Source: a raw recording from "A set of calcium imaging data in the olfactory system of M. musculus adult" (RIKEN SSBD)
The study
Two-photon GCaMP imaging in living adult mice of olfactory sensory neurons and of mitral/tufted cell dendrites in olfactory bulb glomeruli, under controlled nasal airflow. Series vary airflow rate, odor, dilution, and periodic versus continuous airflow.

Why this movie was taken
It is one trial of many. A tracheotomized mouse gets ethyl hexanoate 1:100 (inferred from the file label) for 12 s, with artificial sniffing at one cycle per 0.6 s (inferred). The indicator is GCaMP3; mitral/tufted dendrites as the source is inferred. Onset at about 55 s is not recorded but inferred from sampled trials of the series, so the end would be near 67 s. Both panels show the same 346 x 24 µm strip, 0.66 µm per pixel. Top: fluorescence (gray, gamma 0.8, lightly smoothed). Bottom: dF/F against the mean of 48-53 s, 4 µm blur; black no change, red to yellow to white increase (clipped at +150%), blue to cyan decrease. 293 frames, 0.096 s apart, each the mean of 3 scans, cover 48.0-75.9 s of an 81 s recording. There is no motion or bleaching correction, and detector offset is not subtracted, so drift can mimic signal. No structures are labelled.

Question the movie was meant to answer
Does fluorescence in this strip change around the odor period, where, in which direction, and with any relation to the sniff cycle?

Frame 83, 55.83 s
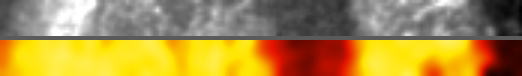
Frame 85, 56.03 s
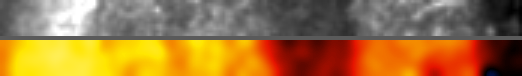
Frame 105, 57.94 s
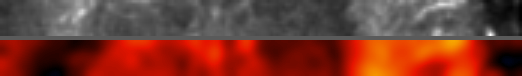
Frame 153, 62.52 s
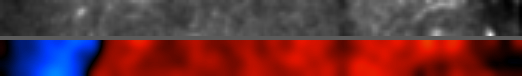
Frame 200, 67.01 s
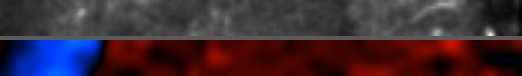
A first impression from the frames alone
One glomerulus switches from the strongest plateau to deep suppression that also removes its airflow rhythm while odor should still be on. Seen: GCaMP3 signal is about twice rest near 56 s, near baseline by 57.94 s, below it from about 58.1 s and about 25% under by 62.52 s, with no sniff cycle. The mottled tufts keep cycling. The suppression is deeper than the pre-odor airflow troughs (about 11-13% below mean), so more than the phasic airflow component is missing; tonic calcium or tonic input is probably lost too. Known: sensory neurons can desensitize or enter depolarization block under strong drive, and inhibition acts within and between glomeruli. The movie cannot choose among these. Bleaching and global movement are unlikely because neighbors stay above baseline across a sharp edge and the signal later recovers.

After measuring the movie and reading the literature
Strong odor silences one glomerulus; rhythm returns shifted
In three of three trials from one field of view, the olfactory bulb unit that reacted most strongly to an odor sank below its resting level and lost most of its airflow-linked rhythm while its neighbours stayed active, and when the rhythm came back its timing was off by about 40% of a cycle.

What cannot be tested comes first. All three trials share one field, odor and dose; there is no blank-air trial, dilution series or presynaptic signal. Cause is therefore inference.

Before odor, the left territory (A) follows the artificial sniff more strongly than its neighbours (0.115 dF/F against about 0.04 in D). At onset it responds most, +0.80 to +0.95, above D and B in 3 of 3 trials. It crosses rest 3-5 s later and settles at -0.27, -0.275 and -0.146. Rhythm nearly vanishes in this trial; the other two keep 12-25% of it. D cycles on until odor ends. The observation is confirmed.

The first reader argued that more than the airflow-locked signal is missing, since suppression exceeds the pre-odor troughs. Slow indicator decay weakens that step: troughs contain leftover calcium, and extrapolating the pre-odor fall predicts about -0.2 to -0.3 without phasic drive, bracketing two trials. The model does not fit everything: trial 20 is shallower than predicted and D's post-odor floor fits only long decay constants. Extra tonic loss is unproven, not excluded.

I favour loss of sensory input by depolarization block or deep adaptation (about 55%). Inhibition is the main rival (about 35%), supported by the near antiphase residue in two trials and a small step up at odor end. Against it, PMC8059884 found suppressed calcium usually accompanied by suppressed glutamate.

Not in the listed finding: when A's rhythm returns at about 71 s, it is displaced by +136 to +143 deg in 3 of 3 trials. All 18 recovery cycles lie 108-158 deg off, against at most 9 deg before odor. C and D stay within 12 deg; B1 moves by up to 35 deg. Absolute phase depends on the assumed sniff frequency, but A minus D does not (128-144 deg). The shift shrinks over successive cycles. Residual odor acting on a sensitive glomerulus is the simplest reading; inverted airflow drive is possible.

Could processing have made this? Averaging three scans and smoothing affect A, C and D alike, so they cannot shift A alone. Clipping affects only the plateau. Unsubtracted offset scales depth, not phase. Drift up to 1.2 um and small sniff-rate movement exist, but A's subregions shift together. The excerpt ends at 76 s, so full recovery is unseen.

The record has no paper text; the likely source, Iwata et al. 2017, could not be opened, and the file label suggests these trials may be plotted there. Adaptation, biphasic responses and loss of inhalation coupling are known (PMC8059884, nearest; also PMC4585128, PMC11908152). The suppression is a new case of a known kind; the post-odor phase shift was not found in what I read.

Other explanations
(1) Lateral or intraglomerular inhibition of mitral/tufted dendrites, about 35%. For: residual rhythm in 2 of 3 trials is near antiphase (about 150-165 deg from pre-odor); a small upward step within about 1 s of odor end, as if inhibition were released; trial 20's depth does not match simple input loss. Against: A is at first the most excited unit; PMC8059884 found suppressed calcium nearly always accompanied by suppressed glutamate. It may coexist with input loss.
(2) Direct odorant inhibition of the receptor, about 5%. Against: response starts with the strongest excitation.
(3) Bleaching, focus or movement, about 3%. Against: sharp edge, active neighbours, 3 of 3 repeats, recovery. Not fully cleared: A drifts up to 1.2 um and its texture correlation falls to 0.72-0.8 during suppression. Apparent sniff-rate movement of A is 0.03-0.39 px and rises in one axis in other2 (0.15 to 0.39 px); it cannot easily give the phase shift, since upper/lower and left/right parts of A shift alike.
(4) Clipping or indicator saturation can hide rhythm on the plateau at 55-56.5 s, not below baseline.
(5) Pump timing change: against, C and D in the same frames stay within 12 deg over 71.4-75 s.

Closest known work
Nearest: PMC8059884 (passages opened). Same: at mitral/tufted dendrites, higher concentration gives stronger adaptation and less inhalation coupling; 3.5% of glomerulus-odor pairs are excited then suppressed; suppression usually shared by glutamate. Left as new: airflow rhythm followed into and out of suppression in one glomerulus, and its return at another phase.
PMC4585128 (opened): 30 s odor habituates mitral/tufted glomeruli, attributed to sensory neurons. Differs: later test pulses, wide-field, no sniff phase.
PMC11908152 (opened): sensitive glomeruli often respond less at higher concentration; model uses inhibition. Differs: across concentrations, not time.
PMC7378796 (opened): airflow locking; putative mitral cells fire earlier during excitatory odor (about 269 to 207 ms). Differs: smaller shift, during odor.
PMC4672005 (opened) and PMC8369031 (review, opened): adaptation changes mitral/tufted responses. Differ: no post-odor rhythm in passages read.
PMC13116878 (opened): airflow and spontaneous sensory firing set glomerular resting calcium, consistent with input loss lowering baseline.
Iwata 2017, Inagaki 2020 and Lecoq 2009 seen only as citations, not opened.

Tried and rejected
Suppression necessarily deeper than phasic loss: not supported, though trial 20 and D fit the phasic-loss model poorly. Complete rhythm loss as general: rejected, 2 of 3 trials keep 12-25%. Return of the original airflow rhythm: rejected by phase, 3 of 3. Phase shift from a wrong sniff frequency: changing the frequency by 0.4% moves A, B, C and D together by about 50 deg, so absolute phase depends on it, but A minus D stays 128-144 deg. Light from neighbours as source of residual A rhythm: unlikely, residue near antiphase to B and C. Movement regression: no clear cause, but not zero. Gray-panel dF/F without black level exaggerates the fall to -0.40, not used. Main's residual phase at 60-66 s too weak to interpret. All neighbours keep phase: narrowed, B1 shifts +14 to +35 deg. A check registration failed, rerun; a check search refused.

